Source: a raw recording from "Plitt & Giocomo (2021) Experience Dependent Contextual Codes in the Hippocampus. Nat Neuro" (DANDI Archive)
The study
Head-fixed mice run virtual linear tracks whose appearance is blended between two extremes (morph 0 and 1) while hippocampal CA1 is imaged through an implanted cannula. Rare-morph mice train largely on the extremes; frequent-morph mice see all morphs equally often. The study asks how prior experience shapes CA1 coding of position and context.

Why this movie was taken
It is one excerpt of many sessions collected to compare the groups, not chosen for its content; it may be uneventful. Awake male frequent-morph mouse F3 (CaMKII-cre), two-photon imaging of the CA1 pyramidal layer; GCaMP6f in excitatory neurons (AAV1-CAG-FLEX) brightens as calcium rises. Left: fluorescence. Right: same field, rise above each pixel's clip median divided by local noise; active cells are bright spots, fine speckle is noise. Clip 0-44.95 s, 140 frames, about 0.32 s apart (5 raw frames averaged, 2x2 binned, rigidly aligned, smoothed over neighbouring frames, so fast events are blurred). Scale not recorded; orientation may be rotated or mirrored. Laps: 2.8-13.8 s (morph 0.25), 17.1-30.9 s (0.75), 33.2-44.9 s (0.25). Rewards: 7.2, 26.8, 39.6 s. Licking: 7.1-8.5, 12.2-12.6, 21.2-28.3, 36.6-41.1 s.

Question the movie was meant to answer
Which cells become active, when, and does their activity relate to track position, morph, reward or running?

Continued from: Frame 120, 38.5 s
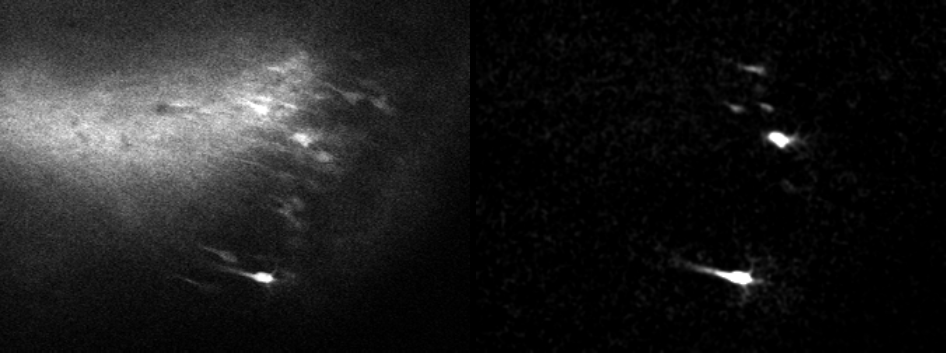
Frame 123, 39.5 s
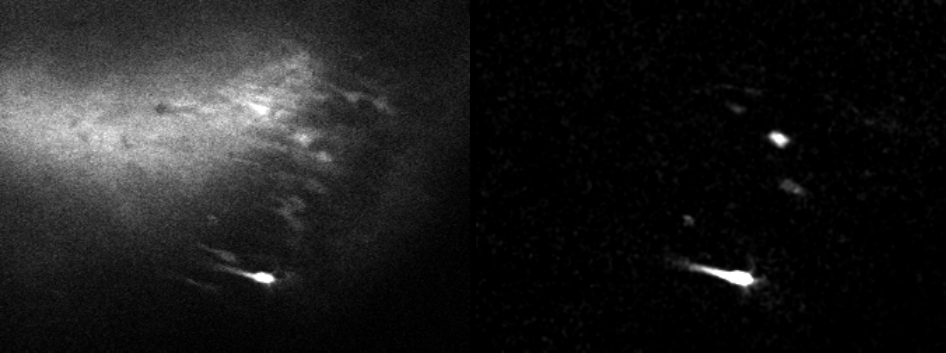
The far CA1 neuron holds its burst near its height up to reward (39.6 s), with no clear sign that it is easing off. Its finest basal processes are clearest at 38.8 s and some have faded by 39.5 s, but its soma and apical trunk stay heavily loaded, the trunk thickening by 39.1 s and keeping its calcium through 39.5 s. The trunk is the better guide, because display saturation hides the soma's own time course. Continued firing is therefore likely while the mouse creeps along at about 8 cm/s, and fading of the fine branches alone does not mark the end of the burst. The load was built before reward, so reward delivery did not start it; location, slowing or anticipation could have.

The neuropil-edge cell loses its fine processes and its soma falls by about a third from its 38.5 s peak, so its firing has probably slowed even though licking continues. The compact cell beside it and the tip process fade nearly to noise.

Between the two strong cells, a diffuse, probably partly out-of-focus cell rises through 39.1 s and holds. A small element near the far cell's apical trunk appears by 39.5 s, too recent to interpret.

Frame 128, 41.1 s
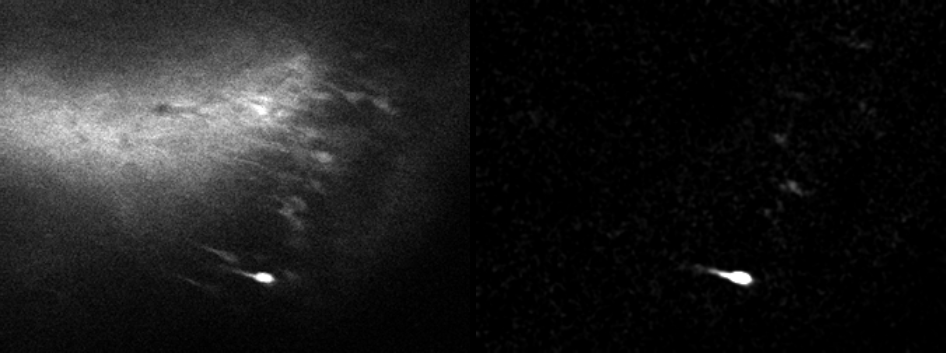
Reward (39.6 s) recruits no strong new CA1 response, and the cells loaded on the approach begin to clear while licking continues to about 41.1 s. The neuropil-edge cell dims steadily from 39.8 s and is barely above noise by 41.1 s, a smooth decay expected once firing has stopped or nearly so. The far neuron's apical trunk is at its fullest around 39.8 s, just after reward, then loses more than half its signal by 41.1 s and shortens toward the soma. Its firing therefore probably lasted through reward and dropped soon after. The soma stays bright, though display saturation hides its early decline and weak residual spiking is possible.

The diffuse cell between them holds level to 41.1 s, suggesting continued firing. The small element near the trunk is gone by 40.1 s, so its event was brief. A faint elongated soma at 40.1-40.8 s is lap 1's neuropil-edge cell, returning at about a fifth of its former strength. It fired around reward on both morph 0.25 laps, at about 220 and then 290 cm, but was silent around lap 2's, so a weak reward-related response is possible.

Continued licking does not sustain the ensemble as a whole, and most of it was loaded before reward, although reward could have prolonged the far neuron's firing.

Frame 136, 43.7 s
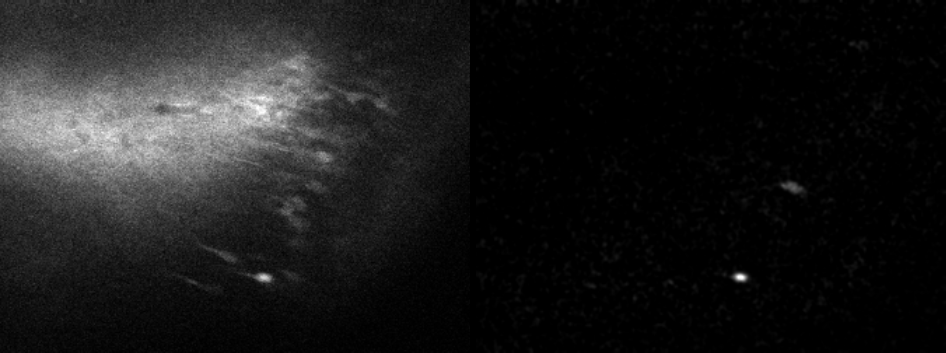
The far neuron continues a long calcium clearance while two weaker CA1 neurons are active in turn after licking stops, later in the third lap. Its apical trunk shortens steadily from 41.4 s and is nearly lost by 43.3 s, leaving a small, dimmer soma at 43.7 s. This smooth decline, with no new rise, fits mostly clearance after firing has stopped or slowed greatly.

Near the neuropil's tip, a cell with a thin process running into the neuropil appears at 42.0-42.4 s, fades by 42.7 s and is gone by 43.3 s, suggesting a short burst. It is a different neuron from the tip cells active late in laps 1 and 2, and it fires earlier on the track, near 315 cm against about 400-425 cm. The three events therefore do not show one repeated late-track field.

A weak cell between neuropil and far neuron almost vanishes by 42.7 s, then rises again by 43.3 s and holds. That is probably a second bout rather than slow clearance. Neither licking nor fresh reward explains these rises, which come as the mouse speeds up to about 60 cm/s; position, running or elapsed time could.

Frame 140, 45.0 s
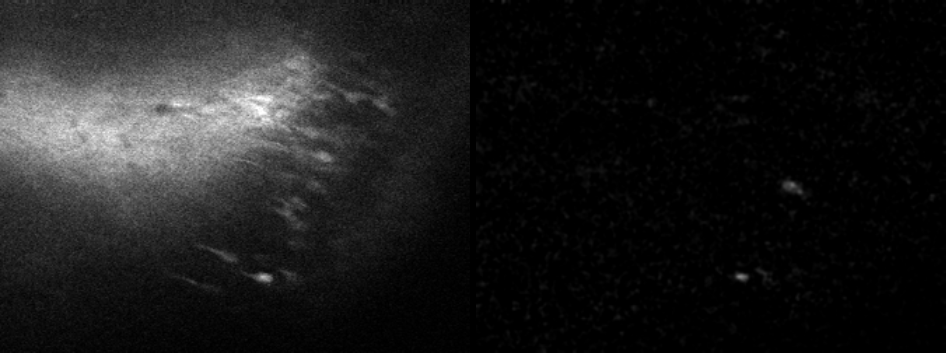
CA1 settles back toward baseline as the third lap ends (44.9 s), with no new strong burst. The far neuron's soma dims from 43.7 s to a weak remnant at 45.0 s but has not quite reached baseline, so its clearance is nearly, not fully, complete. The weak cell between it and the neuropil dims only slightly, so it probably still fires at a low rate, consistent with the second bout noted at 43.3 s.

A faint patch beside the far neuron's soma emerges by 44.6 s and persists. It may be a neighbouring cell, though it barely exceeds noise.

Across the clip, activity passes between small groups, and the strongest neurons around reward differ on every lap, even between the two at morph 0.25. The most repeatable neuron, the one within the neuropil, fired on all three laps but at different places and once between laps. Three laps leave position, reward and morph tuning unresolved, and the clip ends too soon to test for another inter-lap burst.

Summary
CA1 pyramidal neurons fire in bursts, and GCaMP6f reports the resulting calcium in somata and dendrites. Activity passed between small groups while most labelled cells stayed quiet. One neuron was loaded before lap 1 (0.0 s) and cleared by about 6 s. A larger group fired around lap 1's reward (6.5-9.4 s), and other cells followed late in that lap (11-14 s). A neuropil cell burst between laps (14.2-16 s), leaving near silence at 17.1 s. Lap 2 brought brief relays (18-23 s), then one strong cell around reward (26.2-29 s). In lap 3, cells at the neuropil edge, then a distant cell, fired before reward (36.5-39.5 s); the distant cell stayed loaded through reward and was nearly cleared at 45.0 s.

The strongest cells around reward lay in different places on each lap, so they are different neurons.

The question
Partly. The movie shows which cells fire and when, but not what they code. The strongly active areas around the three rewards (6.8-9.4, 26.2-28.8 and 38.2-41.1 s) do not overlap. Lap 1's triangular and elongated cells fired from about 190 cm but stayed silent in lap 3, where the mouse crossed the same stretch at the same morph. Lap 3's distant cell was silent in lap 1 and fired in lap 2 near 160 cm, against 250 cm and beyond in lap 3. Neither morph nor position alone predicts these cells. Weak recurrences exist: lap 1's neuropil-edge cell returned faintly just after lap 3's reward, and lap 2's strong cell had been faintly active near the same place in lap 1 (about 300 cm). The strong bursts of laps 2 and 3 began before reward, as the mouse slowed to about 6-8 cm/s, so position, anticipation and slowing are confounded. Lap entry recruited no clear group in laps 1 and 3. More laps are needed to settle position, morph, reward and running tuning.

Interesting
1. Two laps of the same morph recruited different strong cells near reward (7.8 and 38.5 s). Reward came at 244 and then 289 cm. Some CA1 cells do shift their fields with reward (PMC12229899), but such cells should recur, and only the edge cell did, weakly. Unstable firing is another explanation. The difference is clear; the cause is not. Test: align many laps by position and by reward, and measure each cell's reliability within a morph.

2. One neuron within the neuropil fired between laps (0.6 s) and on all three laps (11.6, 20.0-20.4 and 36.9-37.2 s), near 350, 150-160 and 200-220 cm. Its identity is well supported by its outline, but a single fixed place field does not fit. Several fields, an unstable field or a non-spatial drive could. Test: follow this cell over the whole session.

3. In lap 1, a long dendrite and its soma rose together (7.1-7.8 s), but the dendrite cleared faster, to about a quarter of its peak against half at 9.1 s. Faster extrusion from a thin process could explain it. Decay also differed between somata, with time constants of about 1.0-2.0 s. The bright distant cell (about 1.6 s) was not slower than the dimmer triangular cell (about 2.0 s), so these two give no sign that higher expression slows clearance; residual firing may matter more. Low to moderate confidence. Test: fast imaging of soma and dendrite with simultaneous electrical recording.

